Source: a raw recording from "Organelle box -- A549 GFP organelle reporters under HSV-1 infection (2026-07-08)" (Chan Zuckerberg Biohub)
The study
Live A549 human lung adenocarcinoma cells, each well carrying one GFP-tagged organelle marker, were left uninfected or infected with mCherry-tagged herpes simplex virus 1 at MOI 3 and imaged on a spinning-disk confocal. With this marker there are 18 uninfected fields (wells A2, D2) and 32 infected fields (wells B2, C2).

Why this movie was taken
It is one uninfected control field, well D2, in a collection comparing organelles with and without infection. It was not chosen for what it shows and may be uneventful. Four panels show one field: top left, GFP-TOMM20 (mitochondrial outer membrane), a maximum projection that may not span the whole cell depth; top right, label-free phase, one plane; bottom left, the virus's mCherry channel, one plane, no virus added here; bottom right, Hoechst (DNA), one plane. There are 7 frames, 3 h apart, 0 to 18 h on the clock of the infected wells; cells can move, divide or detach unseen between frames. Scale 0.351 µm per pixel. Fluorescence has gamma 0.7 and fixed contrast; the brightest parts can saturate. Bleaching, drift and focus are uncorrected.

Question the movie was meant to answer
Without virus, what do the mitochondrial marker, cell number and shape, and nuclei do over 18 h, as a baseline for infected fields?

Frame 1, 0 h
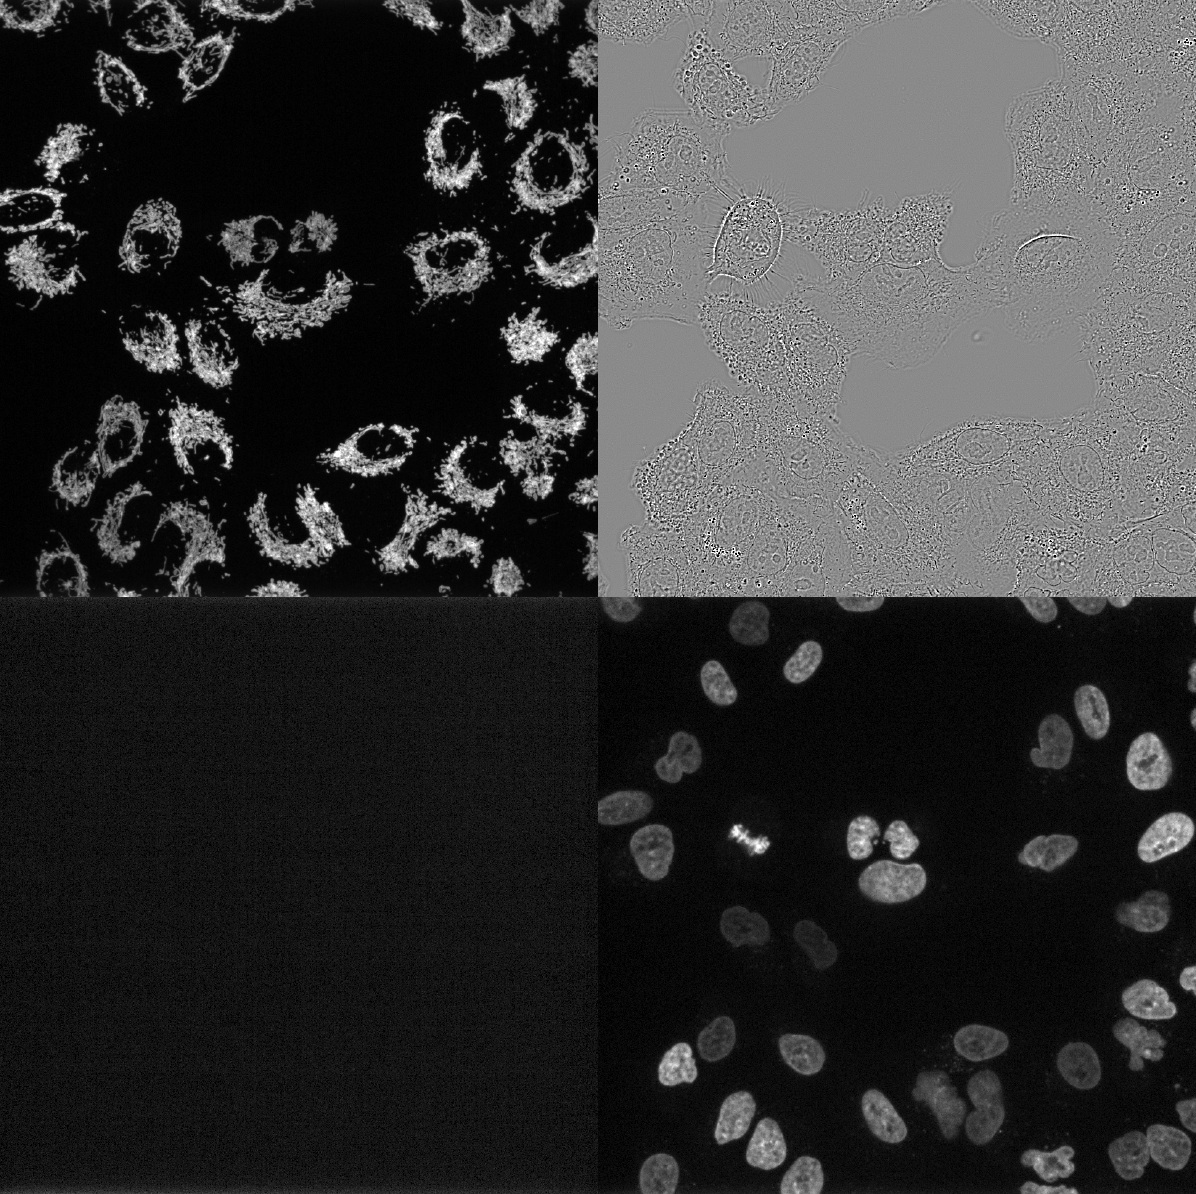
A549 cells are lung adenocarcinoma cells that grow as a spreading, proliferating epithelial sheet, and here they form a subconfluent layer with cell-free gaps they could migrate or divide into. GFP-TOMM20, a receptor subunit of the outer-membrane protein import complex, outlines their mitochondria, which in healthy cells move along microtubules and continually fuse and divide. With no virus added, the series asks how far growth, division and time alone change mitochondria and nuclei, so that HSV-1 effects can be told apart; the mCherry channel shows only background.

The population looks healthy and is cycling. Most cells gather short tubules and threads into rings or crescents around the nucleus, often to one side, with few mitochondria reaching the thin, spread margins. One cell is in mitosis, probably metaphase: its chromosomes are condensed into a plate, and its body has rounded up while retraction fibres still anchor it to the substrate. Its mitochondria surround a cleared central region, probably the space taken by spindle and chromosomes. Nearby, two small, paired nuclei with compact, dimmer mitochondrial clusters are probably recent daughters. Interphase nuclei are mostly smooth ovals, but several are lobed, so irregular nuclei exist here without infection. Their uneven Hoechst signal may reflect DNA content, dye uptake or focal plane.

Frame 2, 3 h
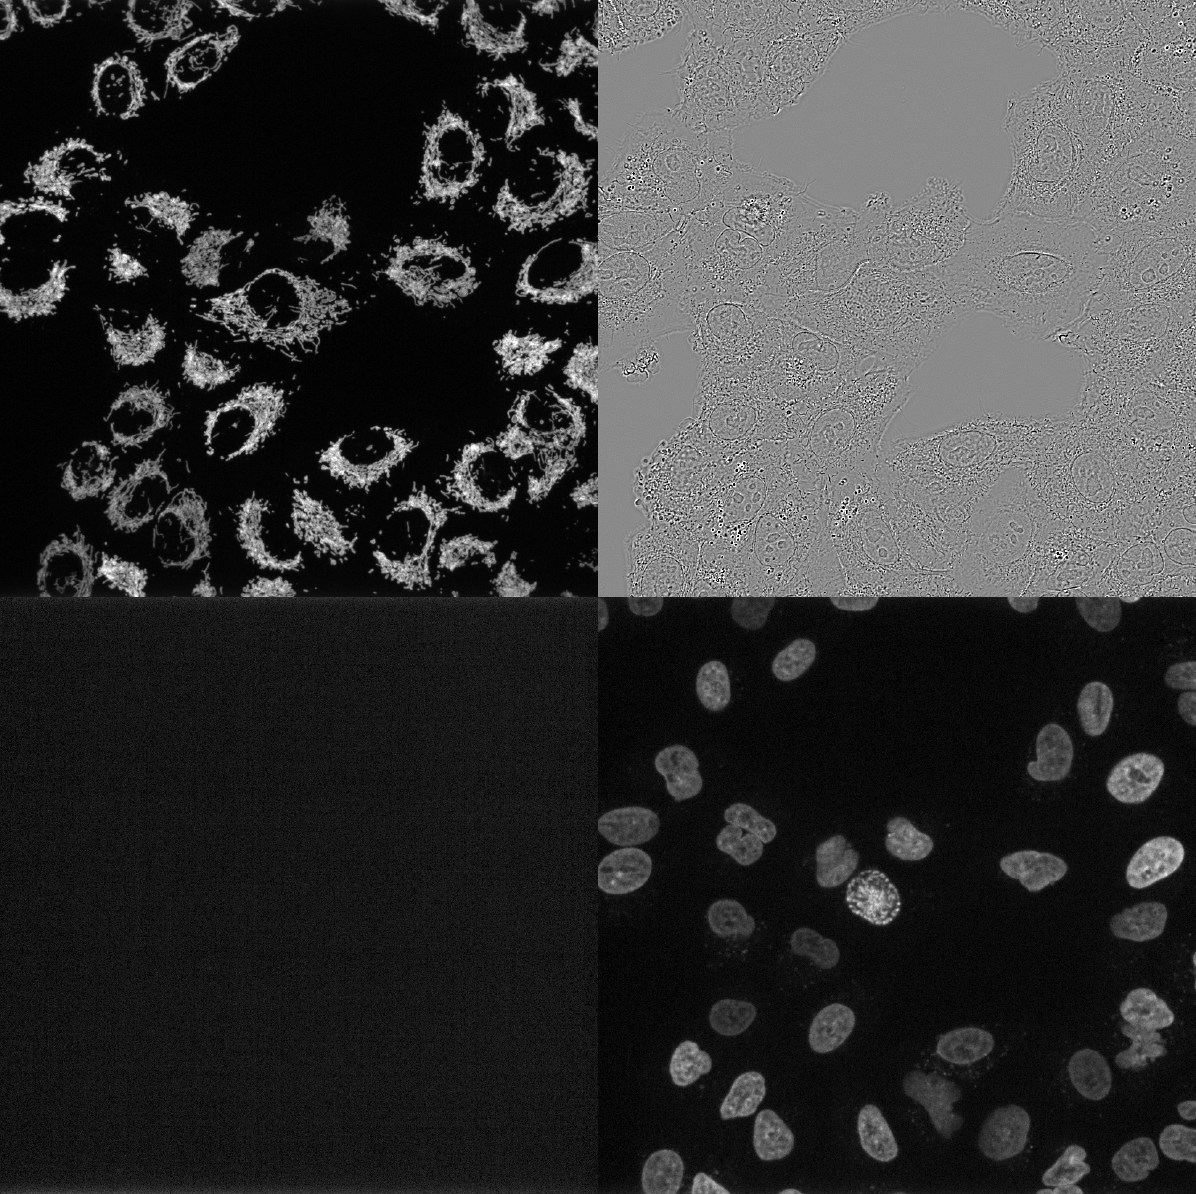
The layer is proliferating and spreading. The metaphase cell has finished dividing: two adjacent nuclei with decondensed chromatin now lie in flattened, re-adhered cytoplasm. Each daughter probably inherited one of the two mitochondrial clusters on the outer sides of the pair. The earlier presumed daughters have separated, their nuclei moving from about 14 to 27 µm apart. Daughters often move apart as they respread, but migration alone could do the same.

The large cell beside them has probably entered prophase. Its nucleus has become rounder and its chromatin is condensed into many bright foci, yet the cell is still flat. Its mitochondria have gone from a one-sided crescent to a network of threads around the nucleus. In many other cells, CDK1 promotes DRP1-driven mitochondrial fission as mitosis proceeds; widespread fragmentation is not evident here.

Neighbouring cells have spread into the lower gap, narrowing it by roughly a third. Interphase mitochondria mostly remain perinuclear, so these division-linked rearrangements of chromatin and mitochondria belong to the uninfected baseline.

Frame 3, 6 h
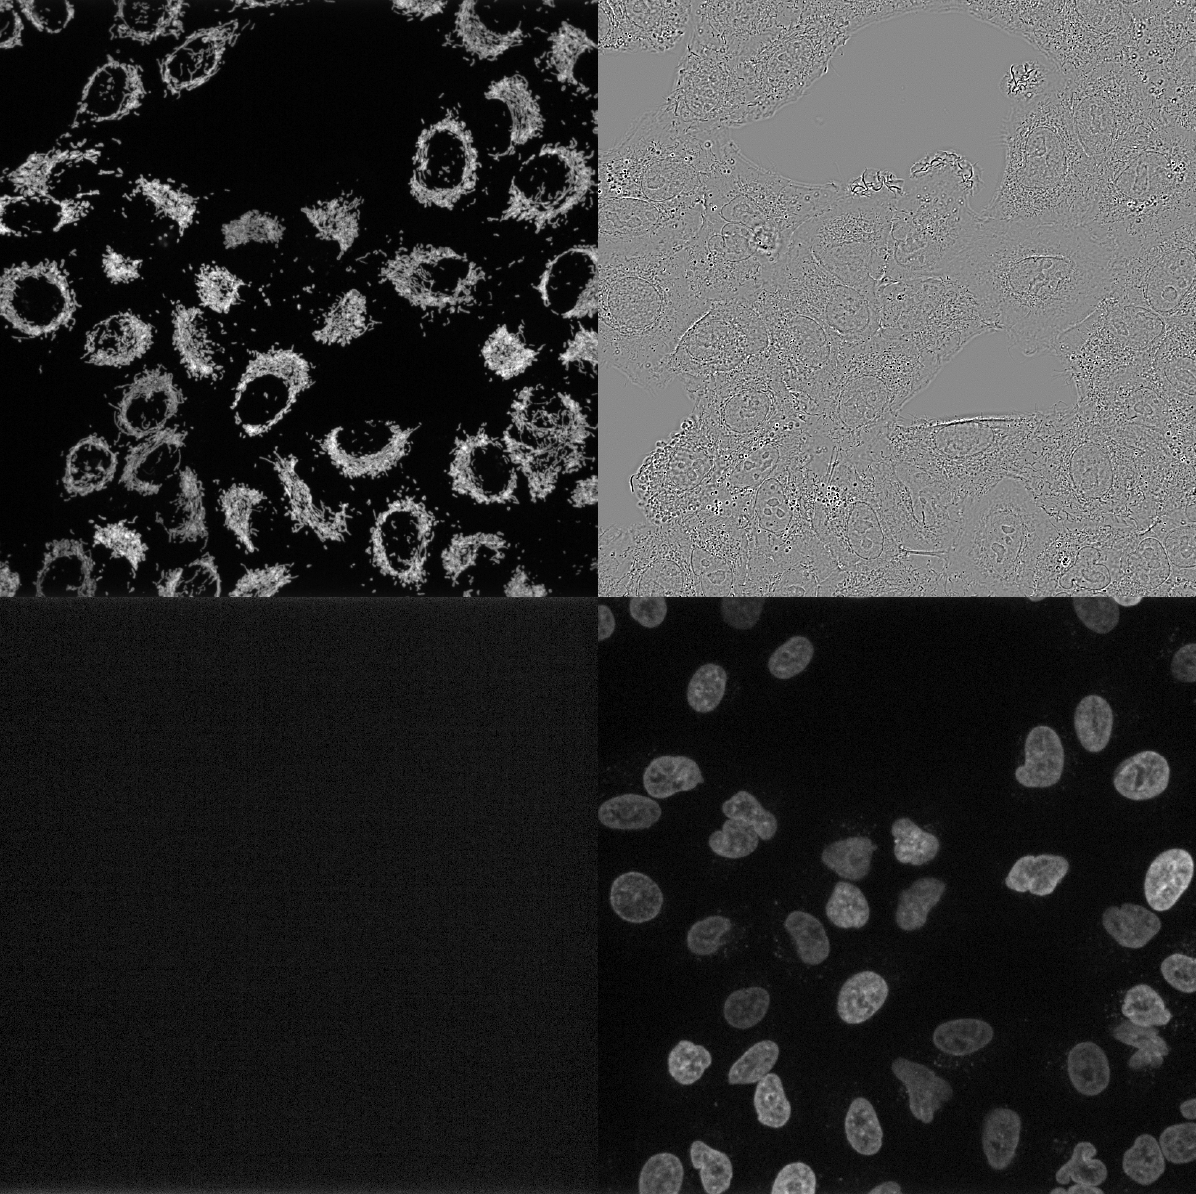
The layer keeps proliferating. The cell called prophase at 3 h has gone through mitosis unseen, which supports that reading: its condensed nucleus is replaced by two decondensed nuclei about 25 µm apart in spread cytoplasm. Its mitochondrial network has been partitioned into two compact clusters, on the outer sides of the daughter nuclei, with short pieces scattered in the cytoplasm between and above them. That repeats the arrangement in the previous division's daughters, whose nuclei still touch. Compact mitochondria placed to one side of the nucleus can therefore follow division rather than infection. No condensed mitotic nucleus is visible now.

Cells are also advancing into free space. The lower gap is smaller, and the separated pair beside the upper gap now has folded, high-contrast edges facing it, probably actin-driven ruffles. Their mitochondria lie between nucleus and ruffled edge, whereas the cell bordering the lower gap has gathered its own into a crescent on the side away from the gap, so position does not simply follow the free edge.

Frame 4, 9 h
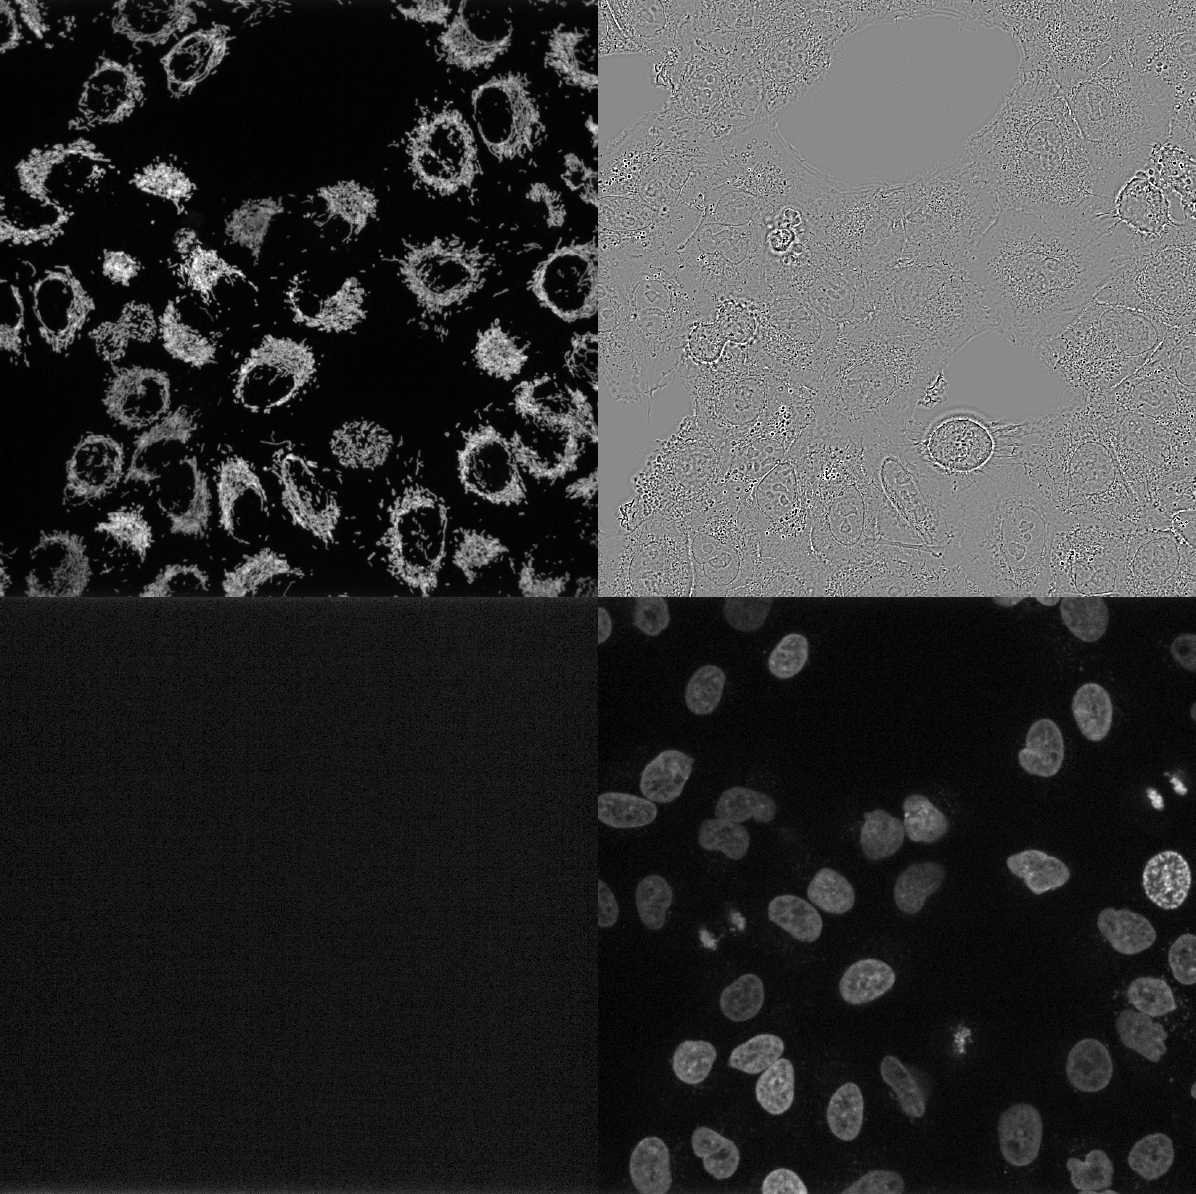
Mitosis is at its busiest so far, with no virus present. Two cells that had single oval nuclei at 6 h are now in late anaphase or telophase: each has two compact chromosome masses, 10 to 12 µm apart, and a body constricted into two lobes. The cell below the lower gap has rounded up on retraction fibres, and its chromosomes are condensed into one small mass, probably prometaphase or metaphase. A fourth, at the far edge, is probably in prophase, its chromatin in bright foci and its mitochondria still a perinuclear ring.

The rounded cell has dispersed its former crescent into separate short rods throughout its body. This fits mitotic DRP1-driven fission, though rounding also rearranges them. Meanwhile, one daughter of the 3 h prophase cell has spread its compact cluster into a crescent, so compaction after division can be temporary.

A small body beside that cell's other daughter is rounded and surrounded by blebs, probably a dying cell or fragment. Its Hoechst signal is barely detectable, perhaps because it sits above the imaged plane. One bleb carries faint, diffuse GFP; the bright mitochondria over its round part may be the neighbour's.

The ruffled pair has lost its ruffles and formed a smooth margin on the smaller upper gap. Their nuclei have come back to about 16 µm apart, so neighbours drift apart and together as they move.

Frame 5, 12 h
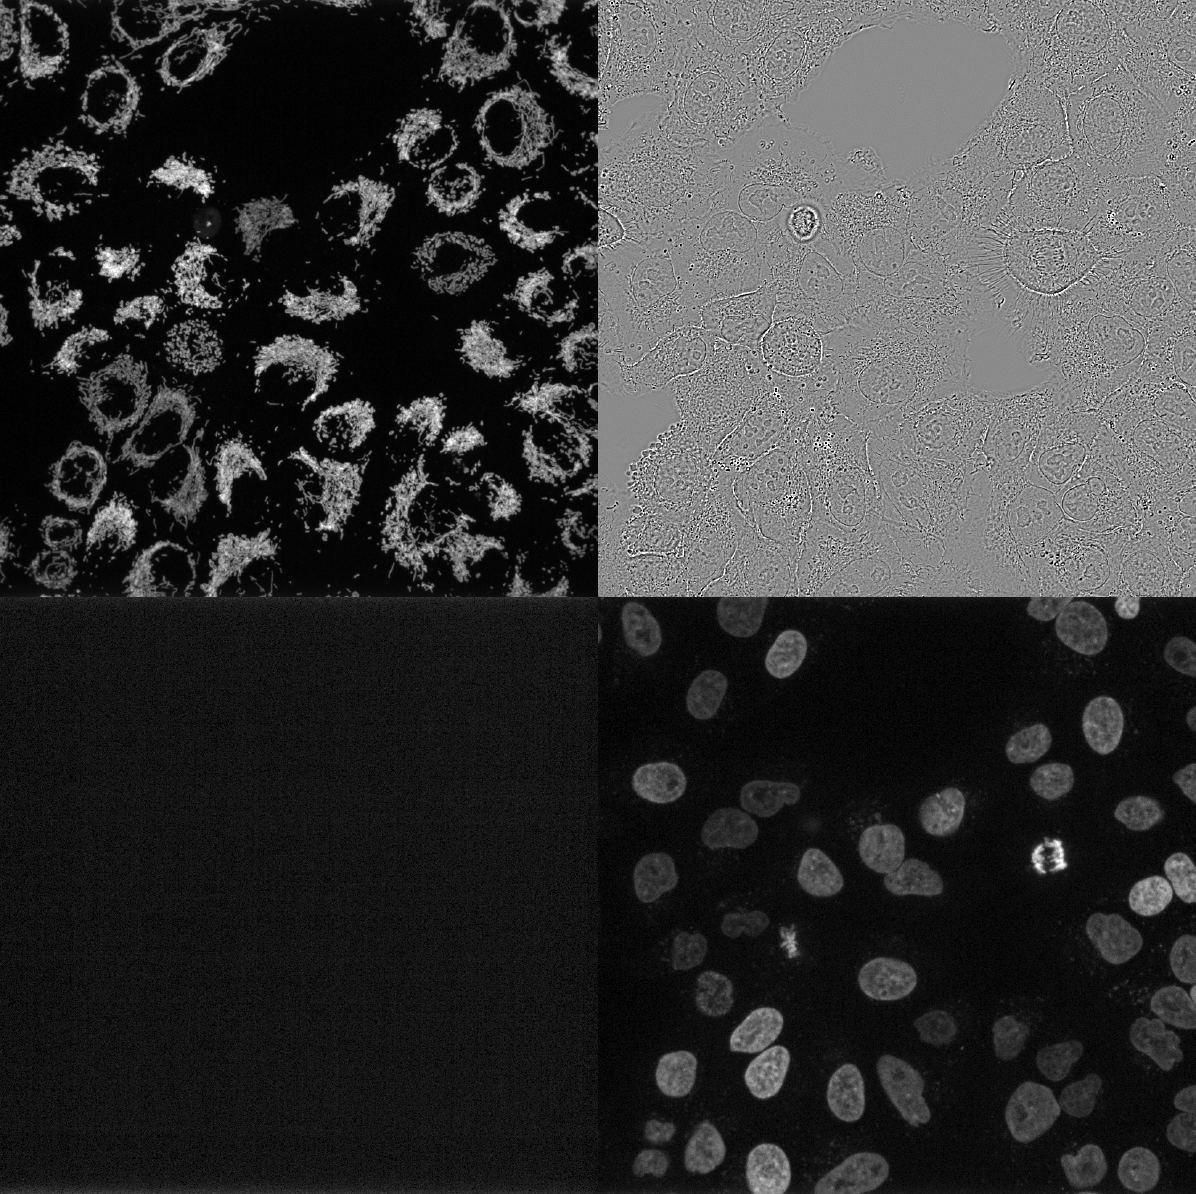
The proliferative burst continues without virus. The two anaphase or telophase cells have completed division, and the far-edge cell called prophase has divided unseen, leaving two touching nuclei. The rounded cell below the lower gap has probably become two respread daughters about 25 µm apart. Paired small nuclei replace single ones at three or so other sites, so several whole mitoses fit between frames.

Two more cells show mitotic chromosomes. One has rounded up around a compact chromosome plate and turned its one-sided mitochondrial cluster into separate short pieces, repeating the 9 h pattern. The other, on retraction fibres above the lower gap, holds short mitochondria around a clear centre; its open chromosome figure, two parallel bands partly joined, suggests early anaphase or prometaphase. A third cell, cut by the field edge, has also rounded on retraction fibres, but its chromosomes are out of view. The new daughters vary: most carry one-sided clusters, but the small lower pair has dim rings.

The blebbing body has become a smooth sphere about 12 µm across, with diffuse GFP and almost no Hoechst signal in this plane. Loss of blebs and of distinct mitochondria fits a dying cell or fragment. Both gaps have narrowed further.

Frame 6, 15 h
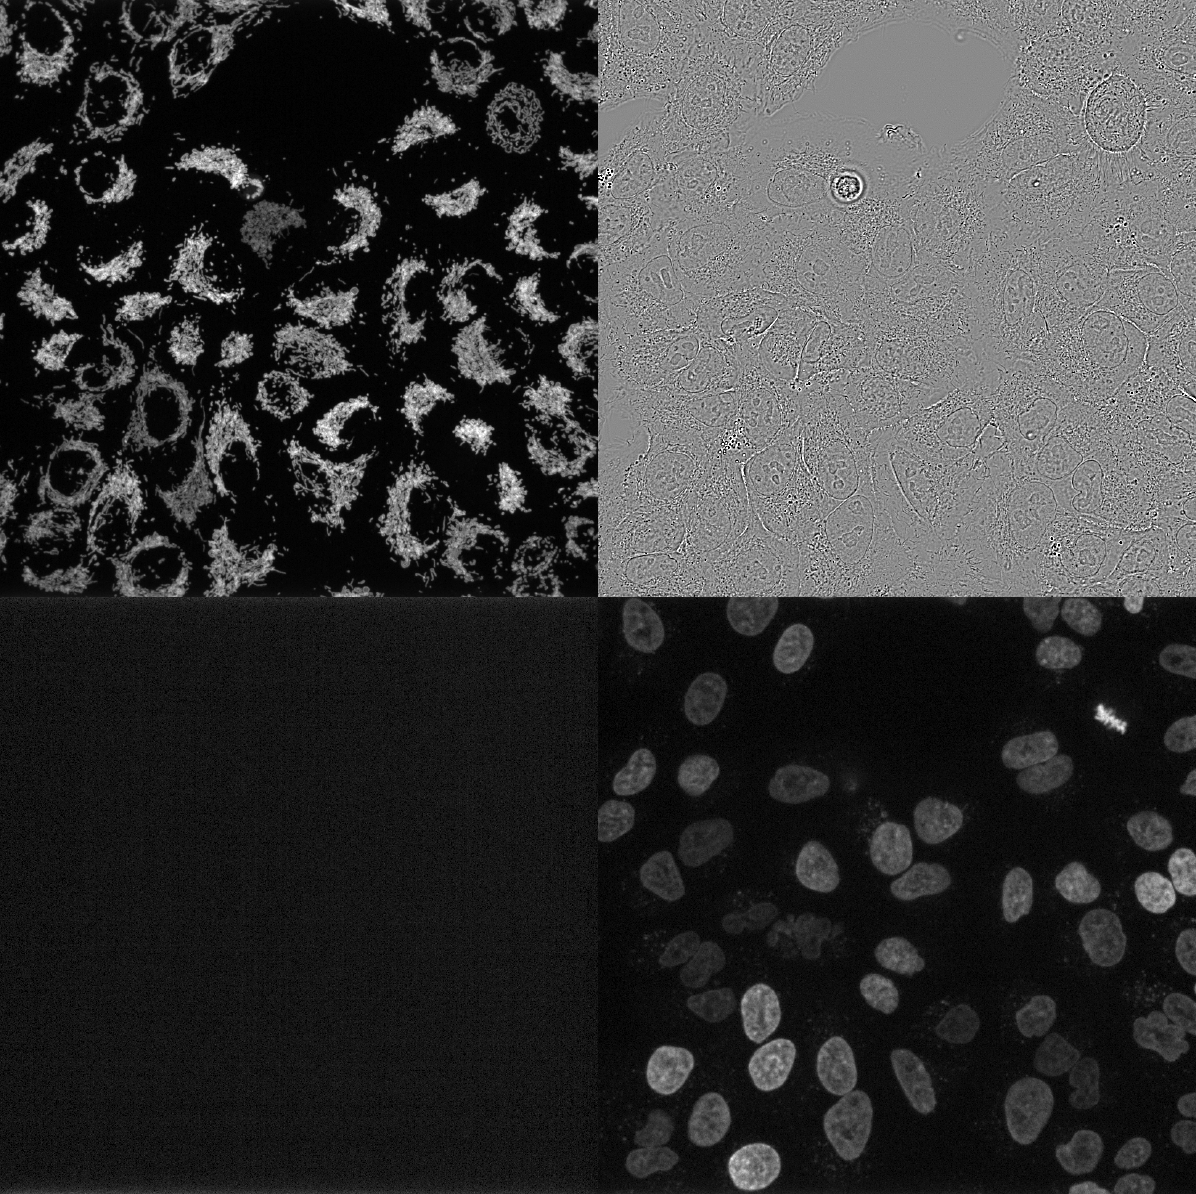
Uninfected cells keep cycling, and their daughters are filling the free space. Both 12 h mitotic cells have divided. The one above the lower gap gave two spread daughters about 22 µm apart, and that gap has all but closed. The other left touching, dim, lobed nuclei, with compact mitochondrial clusters on their outer sides. Lobing can reflect uneven nuclear re-formation, though missegregation is possible. Single nuclei at three or four other sites have become probable new pairs.

A cell one row back from the upper gap is now in metaphase, rounded on retraction fibres. Its perinuclear ring has become short, curved threads, less fragmented than the separate pieces seen in the 12 h metaphase cell, so mitotic mitochondria vary.

The small lower daughters have turned their dim rings into outer-side arrays, so mitochondrial layout keeps changing after division. The presumed dying body persists about 20 µm away, against a neighbour. The ring of GFP-TOMM20 there could be its own membrane or the neighbour's mitochondria; engulfment is not shown.

